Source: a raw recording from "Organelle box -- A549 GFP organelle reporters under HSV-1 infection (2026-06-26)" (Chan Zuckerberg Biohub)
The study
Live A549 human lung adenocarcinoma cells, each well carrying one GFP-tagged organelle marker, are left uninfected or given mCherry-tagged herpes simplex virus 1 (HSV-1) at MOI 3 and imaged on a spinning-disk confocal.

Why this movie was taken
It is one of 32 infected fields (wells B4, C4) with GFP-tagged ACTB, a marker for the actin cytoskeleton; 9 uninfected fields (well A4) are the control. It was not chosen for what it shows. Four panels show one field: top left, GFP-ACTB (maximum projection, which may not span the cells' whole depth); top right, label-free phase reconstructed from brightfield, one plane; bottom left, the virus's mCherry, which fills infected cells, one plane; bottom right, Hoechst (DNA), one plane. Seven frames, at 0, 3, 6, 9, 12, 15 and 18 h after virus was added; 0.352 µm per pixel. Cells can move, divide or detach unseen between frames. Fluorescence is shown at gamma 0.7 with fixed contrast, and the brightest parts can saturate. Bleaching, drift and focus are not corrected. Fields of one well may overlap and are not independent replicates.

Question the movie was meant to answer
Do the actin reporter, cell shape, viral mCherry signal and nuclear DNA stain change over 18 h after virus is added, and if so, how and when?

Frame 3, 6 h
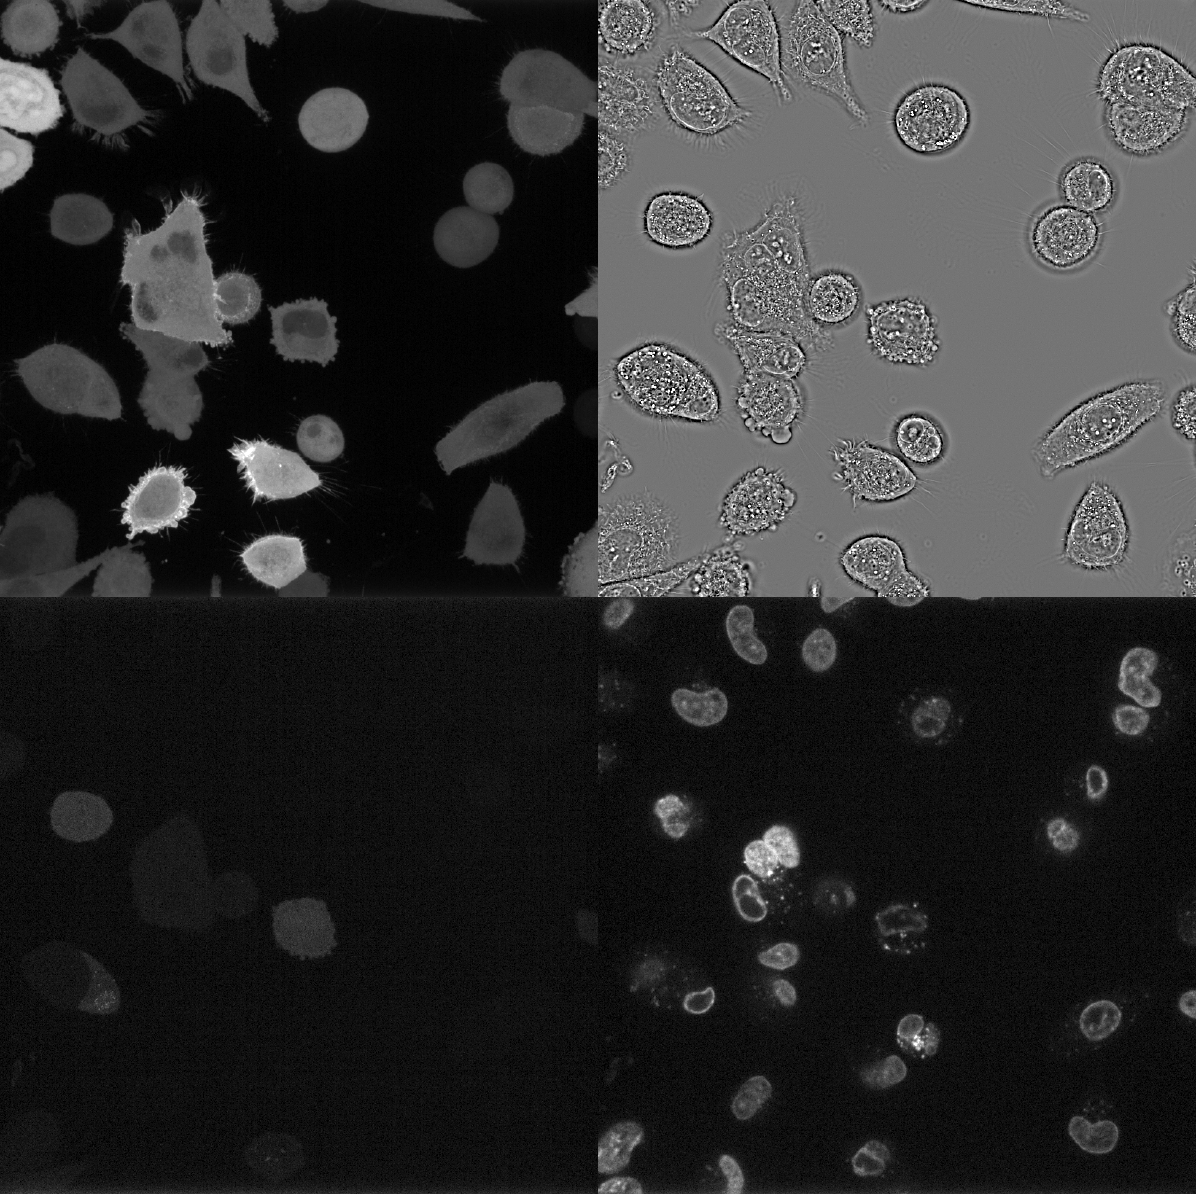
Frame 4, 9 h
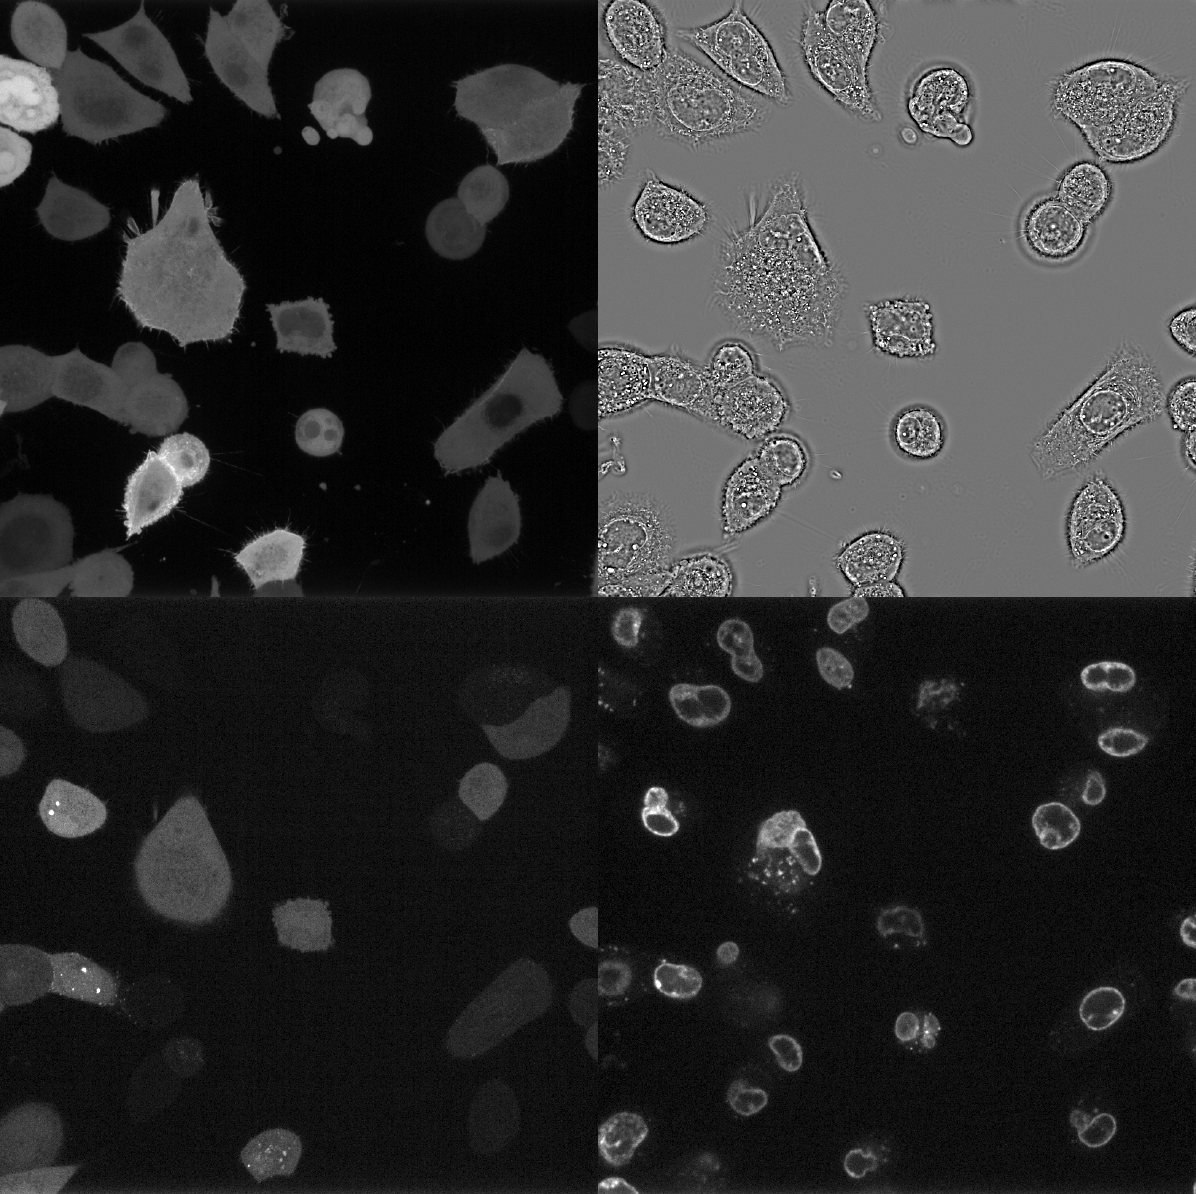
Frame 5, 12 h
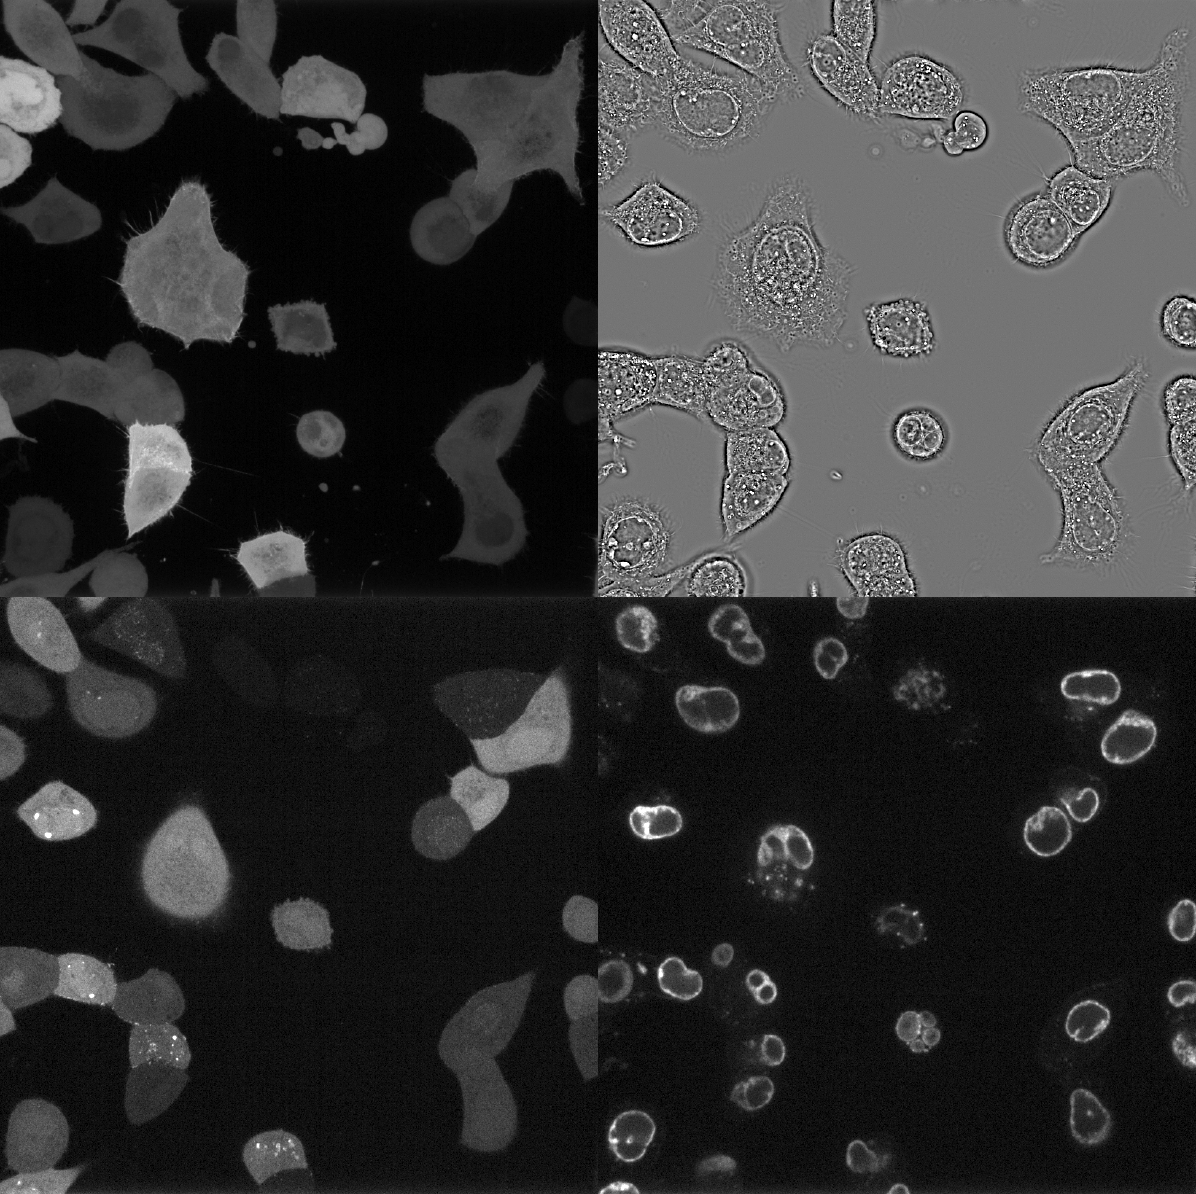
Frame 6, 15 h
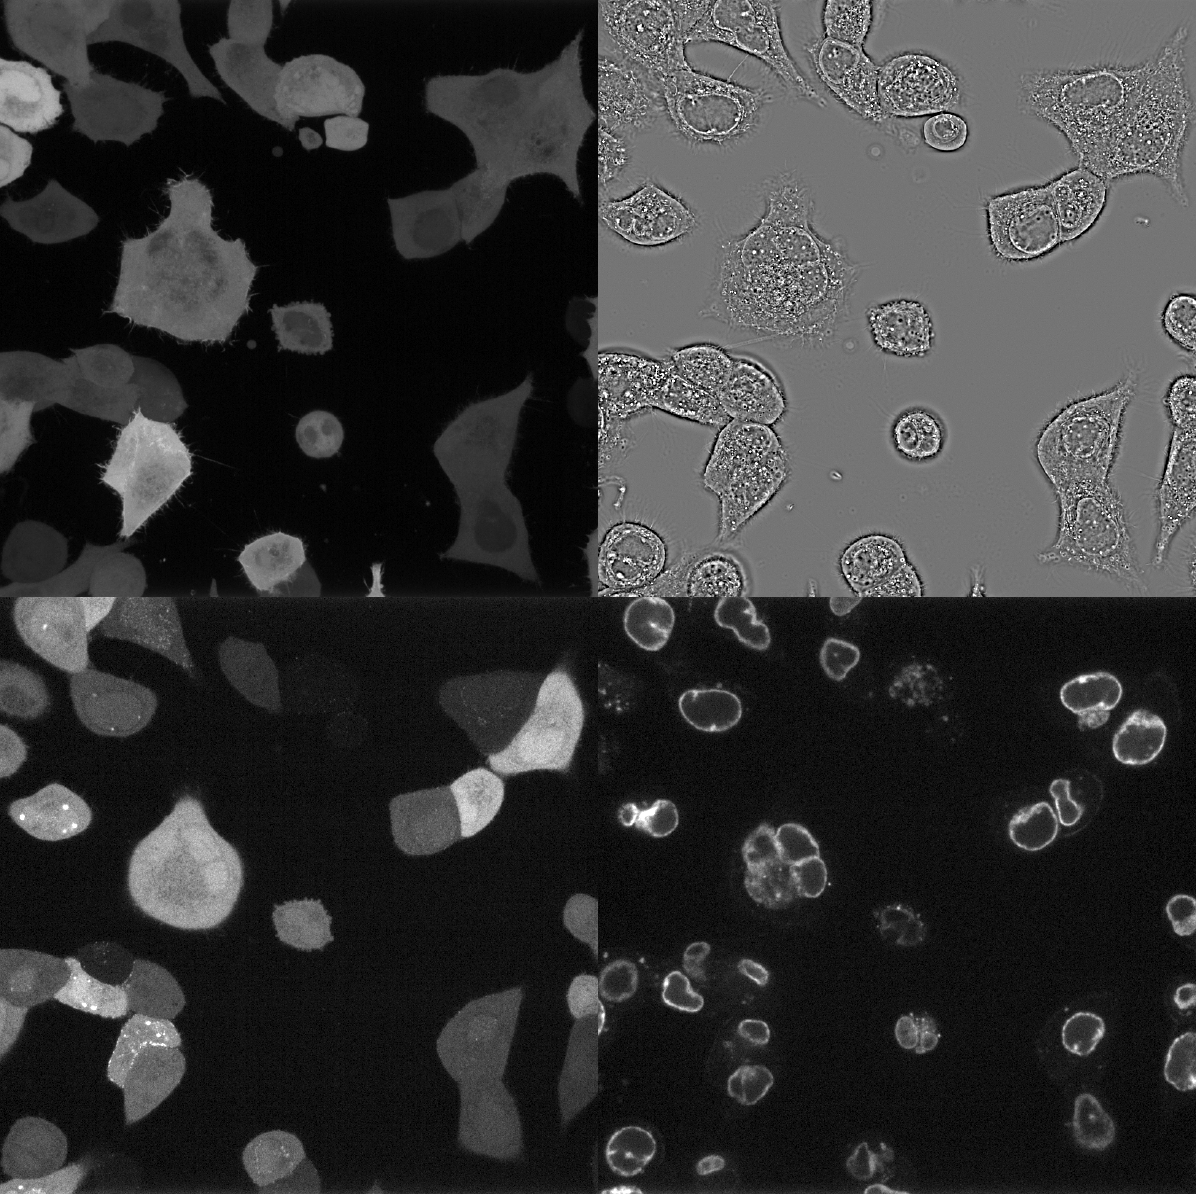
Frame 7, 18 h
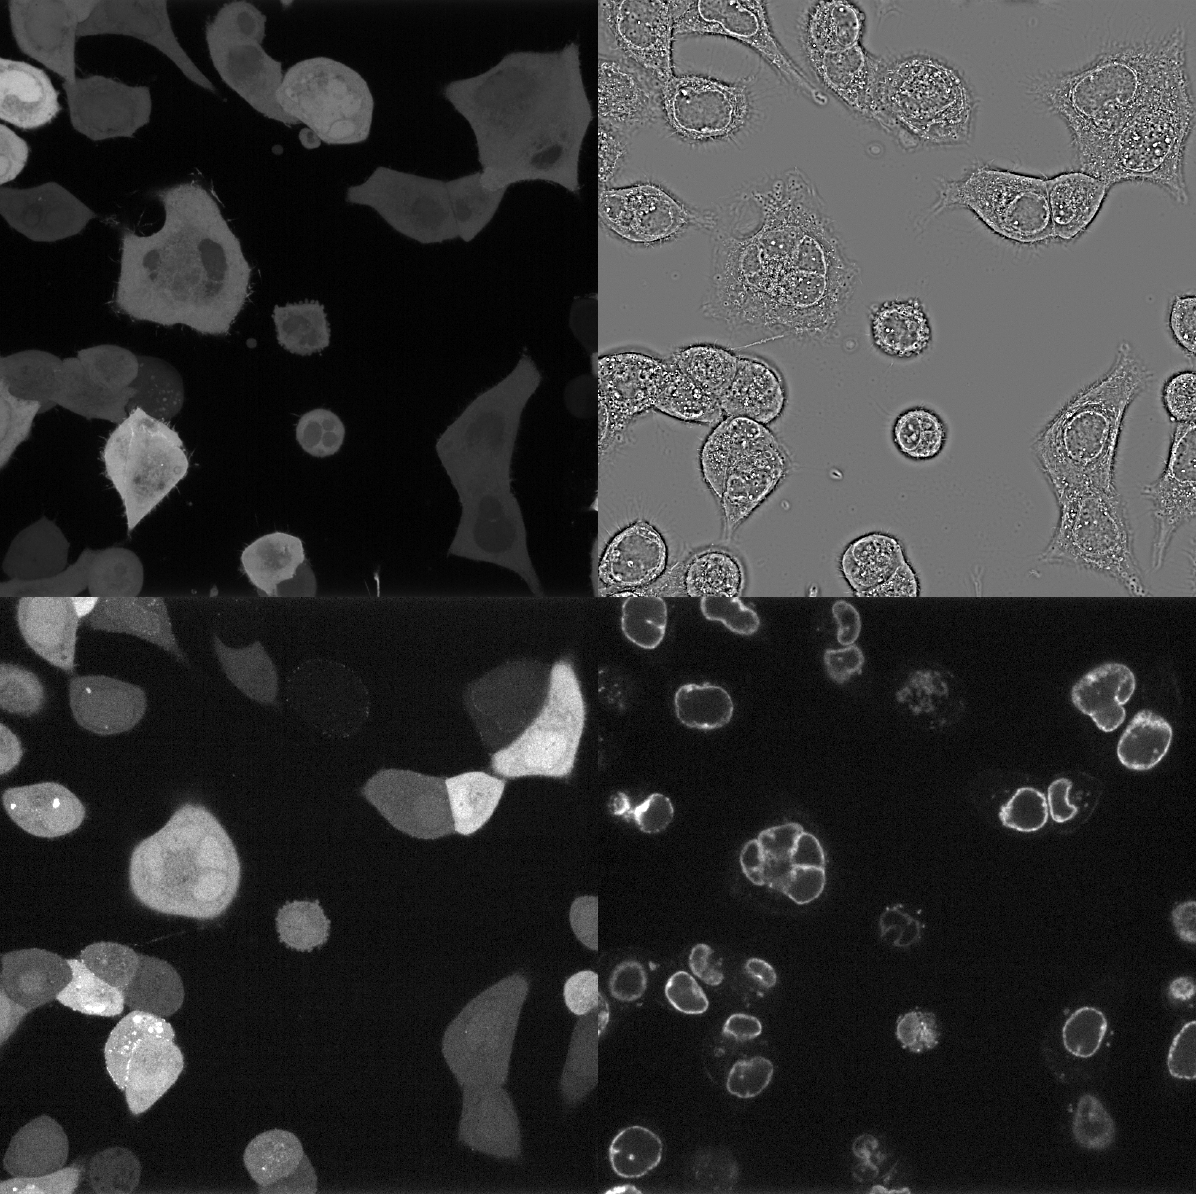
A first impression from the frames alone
Probable fusion leaves a persistent waist, with nuclei still far apart. Frames: two separate cells of different mCherry level at 9 h become one continuous body by 12 h, with no visible step in mCherry or GFP-ACTB. A narrowed waist and two separated nuclear profiles remain to 18 h. Other touching cells in the same field keep sharp mCherry steps. Inference: cytoplasm has probably mixed, yet cortex and nuclei have not reorganised into a compact syncytium, unlike the large cell with clustered nuclei. Cells that converge on equal mCherry without fusing remain possible, because no opening event was captured.

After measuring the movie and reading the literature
Hourglass cell pair: fused or touching, undecided
Two herpes-infected cells come to share one hourglass outline with their nuclei far apart, but their slight differences in actin and viral signal are no larger than those inside single cells, so the images cannot tell one fused cell from two touching cells.

The deciding test, a membrane across the waist in 3D or exchange after bleaching, cannot be run here. What follows is one pair, seen every three hours.

Seen: two infected cells are separate at 9 h and share an hourglass outline at 12, 15 and 18 h. The waist is about 20 µm wide. The nuclei approach from 45 to 33 µm and stop. Viral mCherry, 2.2-fold different at 9 h, is level at 12 h. This part of the first reader's account holds.

The statement that neither signal has a step is only roughly right. GFP-ACTB drops by about 20% at the waist at 12 h, with the brighter side the cell that was brighter before contact; the difference then fades. Cytoplasmic mCherry is level at 12 h but 17-19% higher in the upper half at 15 and 18 h. Taken alone, this suggests two cells that remain separate, because soluble mCherry should stay level in an open channel (general diffusion argument, untested here).

The wider comparison weakens that. Four compact isolated bodies, in seven body-frames, give steps of 0.11-0.39 log2 in GFP and 0.11-0.23 in mCherry with the same scan, which covers most of the hourglass's 0.15-0.30 and 0.19-0.24. A thinner lower lobe could lower both signals. Also against separate cells: no border line is resolved in phase, and the dim cell rose about fivefold in three hours, above all 14 isolated cells measured, none of which began as dim. Obvious borders between other touching cells are much stronger, up to 2.75 log2, but cells that happen to match would not be recognised.

I had used a B_4_6 pair as proof that separate cells can converge and part again. Cytoplasm-only measurement does not support that, so it is withdrawn. Another B_4_6 pair, necked at 12 h, is compact by 15 h; if that is fusion, a waist need not persist, but it is one case.

I put touching cells at 48%, full fusion at 37%, the rest on a narrow pore or overlap. The cause of the waist and any effect of the virus on cortex or nuclei are untested. There is no source paper. The nearest opened paper says HSV-1 fusion is rare without drugs or syncytial mutations, and varied single-cell expression rates are known. The 3D stacks in the archive are the place to settle this.

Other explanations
1. Full fusion with a persistent waist (first reader): about 37%. For: level mCherry at 12 h after a 2.2-fold difference, steep rise of the dim cell, no line in phase, steps within single-body scatter. Against: GFP step at the waist at 12 h, later mCherry inequality; in B_4_6 a necked pair became compact within 3 h (n=1, and it may itself be fusion or incomplete division).
2. Narrow or late pore with slow exchange: about 8%. For: the GFP difference shrinks. Against: mCherry becomes less level over the same time.
3. One cell partly over the other: about 7%. The GFP projection and single mCherry plane could hide the border.
Artefacts: saturation excluded (linear values about 100-150 of 1000). Local thickness and focus are NOT excluded and could make the residual differences; projection could hide a membrane.

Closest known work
Nearest opened: PMC5962101 (passages): says cell fusion rarely occurs in HSV-1 infection and that salubrinal or syncytial mutations (gB, gK, UL20, UL24) give syncytia; Vero cells, fixed ZO-1/DAPI scoring. What would be left as new is only the persistent waist, and that depends on fusion, which is untested. PMC6570482 (passages): single HSV-1-infected cells vary in onset and rate of viral expression; supports the crossover reading; no contact pairs. PMC10507024 (passages): spike-driven fusion in 4D, with mCherry entry, visible pore, widening; different fusogen. PMC10892784, PMC13556964, PMC12499918: abstracts only, syncytial or hyperfusogenic HSV-1. No opened paper describes a long-lived waist in an HSV-1 fused pair; the search was limited.

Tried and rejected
WITHDRAWN from my first draft: a B_4_6 pair offered as proof that separate cells can converge and diverge (mCherry ratios 2.39, 0.97, 0.92, 0.73, 0.71). Some patches lay on nuclei, where mCherry is brighter. In cytoplasm the ratio is 1.14, 0.96, 0.95, 0.90 at 9-18 h, and the phase line may be a nuclear edge. It does not count against fusion.
WITHDRAWN: the claim that the GFP step exceeds within-cell scatter. It exceeded the first two comparators (0.17-0.22) but not a wider set (up to 0.39).
Also: first step scan used a bad mask, redone; first growth segmentation failed, redone. Cytoplasmic Hoechst was too punctate to use. GFP continuity is weak evidence: the top-right pair has a sharp mCherry border with GFP steps of only 0.22-0.30. Left pair in this field loses its mCherry step (log2 1.48, 0.66, 0.28 at 12, 15, 18 h), a possible mixing event, not pursued. Uninfected GFP viewed for appearance only.

